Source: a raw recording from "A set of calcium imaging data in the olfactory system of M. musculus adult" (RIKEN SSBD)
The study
In vivo two-photon GCaMP imaging of sensory neurons, their axon terminals in olfactory bulb glomeruli, and mitral/tufted (M/T) cells, comparing activity during nasal airflow and during odors at several dilutions.

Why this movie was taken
It is one trial of a concentration series with benzaldehyde and valeraldehyde mixtures and no-odor blanks. A living, tracheotomized mouse expresses GCaMP3 (brighter when calcium rises) in M/T cells; the imaged parts are inferred to be dendrites in glomeruli. The odor is a mixture containing benzaldehyde, 1:2700 (read from the file label; proportions unknown). Artificial sniffing, one cycle per 0.6 s, is inferred. Stimulus times were not recorded; onset near 55 s is inferred from other trials, and offset is unknown. Both panels show the same 509 x 24 µm strip, 0.66 µm per pixel. Top: fluorescence in gray. Bottom: dF/F against the mean of 48-53 s: black no change, red +30%, yellow +80%, white +150% or more, blue -25%, cyan -50%. There are 207 frames, each the mean of 3 scans, 0.106 s apart, from 48.0 to 69.8 s of a 73 s recording. The images are smoothed, without motion or bleaching correction. The trial was not chosen for its content and may be uneventful.

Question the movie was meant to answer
Does M/T cell calcium change along the strip during this odor trial, and if so where, when and in which direction?

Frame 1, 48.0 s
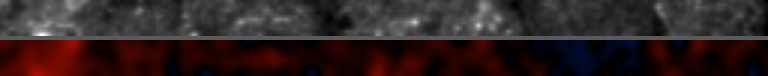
Mitral and tufted (M/T) cells are the output neurons of the olfactory bulb. Each typically sends its apical dendrite into one glomerulus, where its tuft receives glutamate from sensory axons sharing one odorant receptor. Periglomerular and short-axon cells inhibit tufts and axon terminals, also across glomeruli, so an odor can raise M/T calcium in one glomerulus and lower it in another. Nasal airflow alone can also drive sensory neurons, partly through their mechanical sensitivity, so M/T cells are often active before odor. GCaMP3 reports the resulting calcium, slowly enough to blur individual spikes. The trial asks how a benzaldehyde-containing mixture changes this background.

Before the inferred odor onset, the M/T dendrites already show uneven calcium. Mottled patches of neuropil, probably several glomerular tufts, are separated by darker gaps that may be vessels or periglomerular cell bodies. The patch at the end with the brightest spot sits roughly 10-15% above its 48-53 s mean; most others are 3-5% above theirs, and a dim stretch near the opposite end is barely below. Because this frame belongs to the baseline, these differences probably reflect airflow-driven or spontaneous activity, though noise or tissue movement could contribute. One frame cannot show sniff locking. The bright spot itself marks dense labelling or high resting calcium, not necessarily a response.

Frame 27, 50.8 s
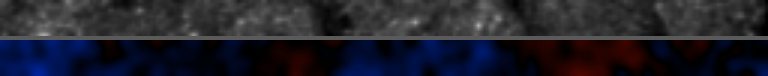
The M/T tufts pulse with airflow around their baseline, with no lasting rise or fall. The patch with the brightest spot peaks at 48.0, 48.6, 49.2, 49.8 and 50.4 s, 7-13% above its mean, and sinks 4-8% below between peaks. This spacing matches the inferred 0.6 s artificial sniff, so each cycle of airflow probably drives a volley of sensory input. The bright-spotted tufts in mid-strip pulse in step, by about 5-8%. The dim stretch does the opposite, only 2-4% in size, and is lowest when the others peak.

Tufts driven by the same airflow would rise and fall together, while tufts that are inhibited or driven at another sniff phase would oppose them. Each fall takes about 0.3 s, which GCaMP3 can follow in blunted form, since it releases calcium with a half-time near 0.13 s at 37 °C in vitro [PMC4630588]. The tissue shifts sideways by less than 0.1 µm at this rhythm, so sideways movement is a poor explanation. A no-odor trial of this series has the same rhythm in the end patch, as expected of airflow. An odor response must outlast or exceed these pulses.

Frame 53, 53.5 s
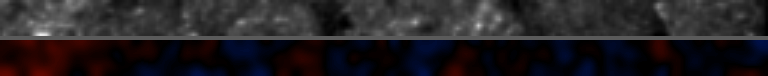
The M/T tufts keep pulsing around their no-odor level, with no sustained activation or suppression before the inferred onset. The end patch with the brightest spot peaks at 51.1, 51.6, 52.2, 52.8 and 53.4 s, about 3-7% above its mean, and falls 9-11% below between peaks. Mid-strip follows in step, somewhat more weakly. The interval stays near 0.6 s throughout, so shared airflow drive is well supported.

Not all glomeruli share one phase. The stretch beside the end patch peaks about 0.1 s before it, as at 52.1 s, and the patch beyond the dim stretch also tends to lead. The neighbor of mid-strip hardly pulses at all. The dim stretch is highest, only 3-5% above its mean, when the end patch and mid-strip are low at 50.8, 51.4 and 52.6 s, so its opposition is small but regular.

Different receptors probably differ in how strongly and when airflow excites them, and local inhibition can delay or invert a tuft's phase. Projection neurons locked to odor-free sniffing at different phases are known in other mice [PMC7378796]. Vertical movement cannot be measured here, but on its own it would not readily give neighboring patches graded delays.

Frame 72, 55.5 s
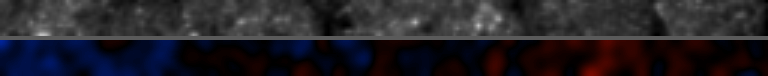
The M/T tufts show no odor response by 55.5 s; they are still following the airflow. The end patch with the brightest spot is high at 53.5, 54.1, 54.6 and 55.2 s, 5-8% above its mean, and low at 53.7, 54.4, 55.0 and 55.5 s, 6-9% below. Mid-strip rises and falls with it, by about 4-8%. Four further cycles at 0.6 s make airflow-paced drive the best explanation.

The dim stretch is raised at these lows, including 55.5 s, when it averages only about 5% above its mean and reaches 15% in one small area. It was equally high at 54.9 s, so this is its usual opposite phase and not early receptor input. Its tufts could be driven late in the sniff or inhibited while the others are excited.

The reversals within 0.3 s are within GCaMP3's reach at body temperature, and movement is not needed to explain them. If odor has already reached the nose near 55 s, it has not yet changed any tuft beyond this rhythm.

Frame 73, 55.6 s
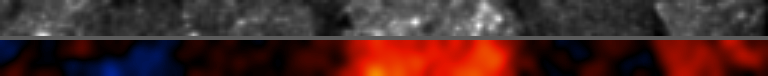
The odor response probably begins here: M/T tufts in mid-strip gain calcium abruptly, from near their mean at 55.5 s to about 33% above it at 55.6 s, with hot areas near 45%. The rise fills about 105 µm and stops at the gaps on either side. Mouse glomeruli have a median diameter near 78 µm [PMC12686850], so this is one large glomerulus or two small ones. A second patch, at the end beyond the dim stretch, rises about 17% at the same time.

Such a sharp, bounded onset fits odor-driven sensory axons releasing glutamate together within one sniff, exciting all the tufts in their glomerulus. It starts where the next airflow pulse was due, but is already several times larger than any before it. The same bright spots strengthen in place, and other patches do not follow, so movement is a poor explanation. Whether the rise lasts is not yet known.

The dim stretch falls back near its mean and the end patch with the brightest spot recovers to its own, both as their usual cycle predicts. Neither shows inhibition.

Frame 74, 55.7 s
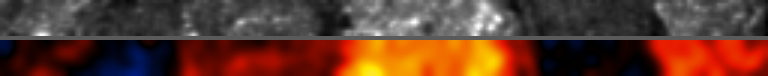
M/T calcium keeps climbing in the mid-strip tufts, from about 33% above the mean at 55.6 s to 58% now. Two successive rises, each larger than any airflow pulse before, strengthen the case for an odor response. GCaMP3 reports calcium with a lag, so glutamate release may already have peaked, or sensory axons may still be driving these tufts.

The patch beyond the dim stretch doubles as well, from about 17% to 33%, so its receptor input is also still building.

The neighboring patch toward the brightest-spot end, near its mean at 55.6 s, now rises to about 14%. Its rise stops at the patch's own far border, which suggests another glomerulus being recruited rather than light spreading from mid-strip. Weaker or later receptor input could explain the delay. The rise is still small, but these tufts had pulsed by only about 2% with airflow, so it is more than their usual flicker.

The dim stretch stays near its mean, so activation remains selective. The stretch beside the end patch is slightly low, as at 55.6 s, too weakly to show inhibition.

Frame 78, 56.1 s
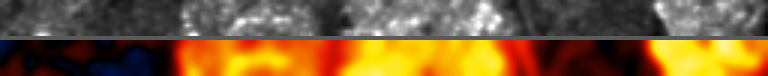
The M/T tufts now carry a strong odor response in three separate patches, each with its own time course. The patch beyond the dim stretch climbs fastest, from 30-40% above its mean to about 80% by 55.9 s, then slows near 80-100%. It overtakes mid-strip, which hovers near 55-65% until 56.0 s before stepping up to about 70-85%. The neighboring patch rises to about 35% by 55.9 s, pauses, then reaches roughly 50-75%, confirming its recruitment.

Different receptor affinities, odor arrival times or local inhibition could set these separate courses. The pause and second step shared by mid-strip and its neighbor come about 0.5 s after the first rise, so a second sniff probably adds glutamate before GCaMP3 has decayed. One repeat does not prove this.

The dim stretch is only slightly raised, and the end patch with the brightest spot stays near its mean. The stretch beside it remains slightly low, which could reflect lateral inhibition but is still within flicker.

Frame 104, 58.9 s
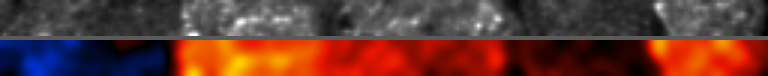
The odor response becomes a train of sniff-paced pulses in two glomeruli, while the third rises and declines smoothly. M/T tufts in mid-strip peak at 56.2, 56.8, 57.4, 58.0 and 58.7 s, each 0.6 s apart, and the peaks shrink from about 80% above the mean to 42%, with troughs falling to about 20%. The neighboring patch pulses about 0.1 s later, is strongest at 56.9 s, near 100%, and still reaches 69% at 58.7 s. The patch beyond the dim stretch climbs to about 105% at 56.6 s and then sinks steadily to about 38%, almost without pulses.

Each sniff therefore renews receptor input to the two pulsing glomeruli, with adaptation or inhibition reducing mid-strip sooner. In the third, slow receptor input that outlasts a sniff could smooth the pulses. In other mice glutamate input itself adapts or persists differently by glomerulus, matching M/T calcium [PMC8059884].

The end patch with the brightest spot rises about 9% at 56.6 s, then sinks to about 10% below its mean by 58.9 s, while its airflow pulses nearly vanish. A no-odor trial keeps those pulses and does not sink, so loss of airflow drive or inhibition is likelier than focus drift. The dim stretch gains only 5-14%, pulsing in opposition.

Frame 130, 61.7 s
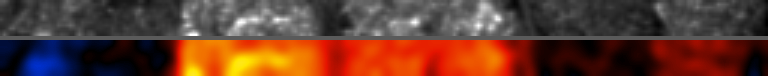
Excitation is now fading in one glomerulus while two others are renewed by every sniff. M/T tufts beyond the dim stretch fall steadily from about 38% to 15% above their mean, without pulses and too slowly to be GCaMP3 decay alone, so their receptor input is probably adapting or being inhibited. The neighboring patch declines only slightly: its peaks go from about 68% to 57%, and its troughs stay near 40%. Loss of odor alone would not explain the difference.

The neighbor and mid-strip pulse together at 59.3, 59.9, 60.5, 61.1 and 61.7 s, in step with the inferred 0.6 s sniff. Mid-strip swings between about 40% and 12-17%, a nearly steady response. Its pulses and the neighbor's are much larger than before odor, while the end patch and the fading patch hardly pulse, which movement of the whole tissue would not produce.

The end patch with the brightest spot stays about 8-17% below its mean, making suppression more likely. It dips slightly when the active patches dip, arguing against simple moment-to-moment opposition. Lost airflow drive or slow inhibition fits better; in other mice, suppressed M/T calcium nearly always came with reduced glutamate input [PMC8059884].

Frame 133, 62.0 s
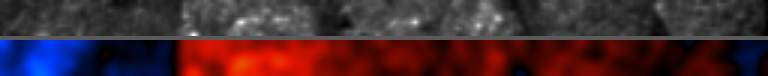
Calcium falls in all three activated glomeruli at once, which may mark the end of odor. The neighboring patch drops from about 57% to 26% above its mean, well below its troughs near 40% in earlier cycles. Mid-strip falls from 38% to 11%, about as deep as its usual trough. Tufts beyond the dim stretch, which had been declining slowly, drop from 15% to 4%.

Part of this is the normal slide from a sniff-driven peak into a trough, since the fall takes 0.3 s, half the sniff cycle, and is no faster than earlier ones. The neighbor's extra depth and the abrupt loss in the slow patch suggest that glutamate input has lapsed. Three other odor trials of this series also change pattern near this recording time, and the no-odor trial does not, so odor offset is a plausible cause although valve times are not recorded. The next peak will help tell.

The end patch with the brightest spot sinks from about 7% to 17% below its mean, and the stretch beside it turns slightly low. Inhibition driven moment to moment by the active glomeruli should ease as they fall, so shared airflow drive or slow inhibition fits better. The dim stretch instead rises, from about 4% to 10%.

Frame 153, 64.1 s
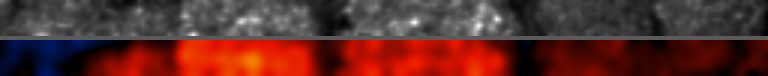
The glomeruli now separate: M/T tufts in mid-strip sink below baseline and then re-excite, while their neighbor stays active. Mid-strip misses the peak due near 62.3 s, falls to about 12% below its mean at 62.7 s, and then climbs sniff by sniff, to 2% at 62.9 s, 18% at 63.5 s and 26% and rising at 64.1 s, dipping between. The neighbor settles at about 25-43%, roughly two-thirds of its earlier average, and its sniff pulses almost disappear. Its input has changed in kind, perhaps to a slow remnant of the odor response.

Mid-strip's low is more than a sniff trough; glomerular inhibition or a lapse in receptor input could cause it. Its stepwise rebound, bounded by the gaps, probably reflects renewed airflow-paced drive or release from inhibition, perhaps after odor offset.

The stretch beside the end patch changes at the same time. Held near or just below its mean since onset, it jumps from -4% to about 16% at 62.4 s and pulses with each sniff, a return of airflow-driven activity. The end patch with the brightest spot is deepest at 62.1, 62.7 and 63.3 s, but its peaks recover to about 3% below its mean, so its suppression is paced and reversible. Beyond the dim stretch, tufts pulse again near baseline.

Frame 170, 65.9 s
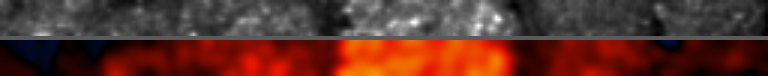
M/T activity shifts between the two glomeruli: mid-strip tufts build a second excitation with every sniff while their neighbor's long response fades. Mid-strip peaks at about 33% above its mean at 64.2 s, 46% at 64.8 s and 55% at 65.3 s, and its troughs rise too, from 13% to 27%, so the rebound seen at 64.1 s was more than one sniff peak. The neighbor holds near 35% until 64.8 s, then slides smoothly to about 18% by 65.9 s, with hardly any pulses.

Because mid-strip rises before the neighbor clearly falls, release from the neighbor's inhibition is a poor explanation. The reverse, mid-strip recruiting inhibition onto its neighbor, fits the order but is unproven. Odor offset could also end the neighbor's drive and trigger a rebound in mid-strip. Opposite changes on fixed landmarks argue against movement.

The dim stretch gains calcium as well. Its peaks grow from about 9% at 64.5 s to 18% at 65.0 s and 23% at 65.7 s, each in a mid-strip trough, so its tufts seem to be driven at another sniff phase. The end patch with the brightest spot reaches its mean at each sniff peak, but still dips 8-12% below between them, so its suppression is weakening. Beyond the dim stretch, tufts only pulse around baseline.

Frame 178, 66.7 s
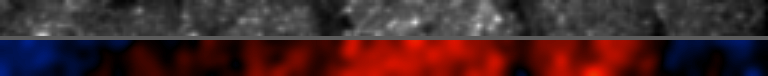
M/T tufts in mid-strip rise and fall with the inferred sniff while their second excitation weakens. Their calcium peaks near 50% above its mean at 66.0 s, falls to about 19% by 66.3 s, and reaches only 32% at the next peak, 66.5 s. With the growth of the last sniffs reversed, receptor drive may be fading or inhibition growing, although one pair of peaks cannot establish the trend. The neighbor also declines, from about 19% to 7%, without matching these swings.

The end patch with the brightest spot follows mid-strip, about 5% above its mean at 66.0 s and 10% below at 66.3 s, so its suppression still returns between sniffs. The dim stretch does the reverse, reaching about 22% at 66.2-66.3 s, sinking to 10% at 66.5 s, and rising again to 17% at 66.7 s. These tufts could be driven at a later sniff phase or released from inhibition.

Mid-strip's fall is spread over 0.3 s, like its earlier sniff-paced falls, and GCaMP3 can follow it. The neighbor shows no comparable pulse although it is still slightly raised, so a focus shift shared by the whole strip is not a good explanation.

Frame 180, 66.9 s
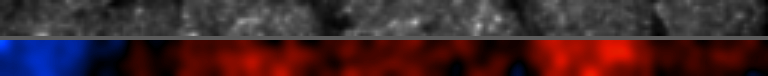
M/T tufts in mid-strip fall into another trough one sniff after the last, as their second excitation keeps fading. Calcium drops from about 21% above its mean at 66.7 s to 8% at 66.9 s, below the 19% trough at 66.3 s. With peaks and troughs now both lower, waning receptor drive or growing inhibition is better supported. Both halves of mid-strip fall together, so they behave as one glomerulus or as two driven alike.

The end patch with the brightest spot sinks again, from about 6% to 14% below its mean, while the dim stretch stays near 22-25%, repeating the opposition seen at 66.3 s. The patch beyond the dim stretch rises, from slightly below its mean to about 7%, well before mid-strip is due to recover. The neighbor also rises slightly, to about 13%, so the fall is not shared across glomeruli.

These patches thus sit at several points of the sniff cycle and not just at two opposite ones. Receptor-specific timing of airflow drive, or local inhibition, would produce this spread more readily than a single focus shift, though vertical movement cannot be excluded.

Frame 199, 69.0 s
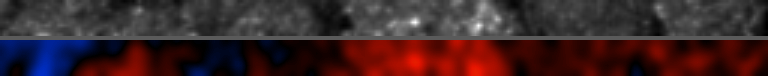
The mid-strip M/T tufts are now dominated by sniff-paced rises and falls around a low level, while their neighbor's long odor response ends. The neighbor slides slowly from about 13-15% above its mean to zero by 69.0 s, consistent with receptor input lapsing or adapting.

Mid-strip peaks at 67.2, 67.8, 68.4 and 69.0 s, at about 16-21%, and returns to 1-3% between peaks. The peaks no longer shrink, so the second excitation has given way to a steady airflow rhythm, still larger than the 5% pulses before odor.

The end patch with the brightest spot peaks with mid-strip and is deepest, 16-19% below its mean, at 67.6, 68.1 and 68.7 s. The dim stretch peaks in those troughs, at about 17-22%, half a cycle out of step. The patch beyond it peaks in between, roughly 0.1-0.15 s before mid-strip. Four successive cycles at 0.6 s support airflow-driven activity with a phase particular to each glomerulus, set by receptor timing or inhibition. A shared focus shift would not easily give this spread of phases or the neighbor's slow decline, although it could add to the size of some swings.

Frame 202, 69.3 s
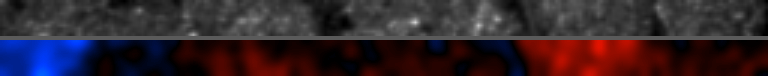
M/T tufts in mid-strip slide into another trough, from about 19% above their mean at 69.0 s to 2% by 69.3 s, while tufts in the dim stretch gain calcium, from about 6% to 18%. The exchange takes about half a sniff, and this low comes five cycles after the one at 66.3 s, so these glomeruli are probably driven at opposite sniff phases. Release of the dim stretch from inhibition would also fit.

Both halves of mid-strip fall together, as expected of tufts sharing one input. The end patch with the brightest spot sinks as well, from about 7% to 17% below its mean across its whole width.

This fall resembles the earlier ones in pace and is not too quick for GCaMP3 at body temperature. Landmarks hold their places, so the exchange is better explained by airflow-paced input than by movement. The neighbor rises only to about 5%, too little to show that its response has returned.

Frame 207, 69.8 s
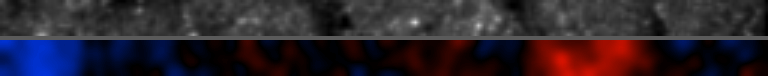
M/T tufts now complete one full rise and fall in about 0.5 s. Mid-strip climbs from about 2% above its mean at 69.3 s to 15% at 69.5-69.6 s and returns to 2% by 69.8 s. The end patch with the brightest spot follows, from 17% below its mean to about 5% below and back to 14%, while the dim stretch dips from 18% to 8% and recovers to 18%, with a hot area near 27%. This continues the 0.6 s rhythm with the dim stretch in opposition, as opposite sniff-phase drive predicts. Tufts beyond the dim stretch peak earlier, at about 12% near 69.4 s, so more than two phases are present. The rise and fall are similarly quick, but a small signal of this period is within GCaMP3's reach, and tissue movement is not required.

The neighbor reaches only 8% and fades to about 1%; its odor response has not returned. The trial's strongest evidence remains the bounded onset near 55.6 s in three patches and their separate courses afterward. Suppression of the end patch is plausible: its average lies about 10% below the mean, while the same patch in a no-odor trial ends only slightly low.

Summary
Mitral and tufted (M/T) cells receive receptor-specific glutamate input in glomeruli, where local interneurons shape how long each responds. From 48 to 55.5 s, calcium pulsed every 0.6 s with the artificial sniff, by 13% or less, with the dim stretch weakly opposed. At 55.6 s, tufts in mid-strip and in the patch beyond the dim stretch brightened abruptly, and the patch next to mid-strip, toward the brightest-spot end, joined from 55.7 s.

Their courses then separated. The patch beyond the dim stretch peaked near 105% over baseline at 56.6 s and declined smoothly, with a last drop at 62.0 s. Mid-strip and its neighbor pulsed with every sniff. The neighbor peaked near 100% at 56.9 s and still reached 57% at 61.7 s. Mid-strip peaked near 80% at 56.2 s and then swung between about 15% and 40%. Near 62 s the pattern broke: all three fell, the neighbor lost its pulses and faded to zero by 69.0 s, and mid-strip sank 12% below baseline at 62.7 s before a second, sniff-paced excitation to 55% at 65.3 s. The end patch with the brightest spot sank from about 58 s, largely lost its pulses, and partly recovered near 65 s. The dim stretch rose to 18-25% at its peaks after 65 s.

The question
Yes. M/T calcium rises in three patches: the frames at 55.5 and 55.6 s show the bounded onset, 55.7-56.9 s the recruitment and peaks, and 61.7 s the separate courses. Fixed landmarks, sideways shifts below 0.2 µm and a no-odor trial without such rises make movement a poor explanation. A decrease in the end patch is likely (58.9, 62.0, 69.8 s): it comes with loss of airflow pulses, and the same patch does not sink comparably without odor. The onset matches the inferred odor time, and other odor trials also change near 62 s, so odor probably ended about then. Without valve times and repeats, this trial cannot prove odor causation or offset, separate the mixture's components or show dependence on concentration.

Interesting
1. Mid-strip falls below baseline at about 62.3 s while its neighbor stays active, then is excited again. I am confident of the sequence, and moderately that it follows odor offset: a weaker benzaldehyde-mixture trial shows the dip with only a small rebound, and a valeraldehyde-mixture trial shows suppression during odor and a large rebound after. Inhibition, or receptor input suppressed and then released, could cause it. Recorded valve times, varied odor durations and imaging of sensory axon terminals would test it.

2. Glomeruli pulse at different phases of the sniff: the dim stretch is half a cycle from mid-strip, and after 62 s the patch beyond it leads by about a quarter. Confidence in the phases is high, in their cause low; receptor timing or inhibition could set them. Recording sniff phase, stopping airflow, and imaging a calcium-insensitive second fluorophore would separate these from vertical movement.

3. After about 62 s the neighbor stays 25-43% above baseline for almost 3 s with hardly any sniff pulses, although it had pulsed strongly before. Lingering odor, slow receptor input or dendritic self-excitation could hold it there. Confidence in the observation is high, in any cause low. Imaging glutamate on the same tufts would show whether input persists.

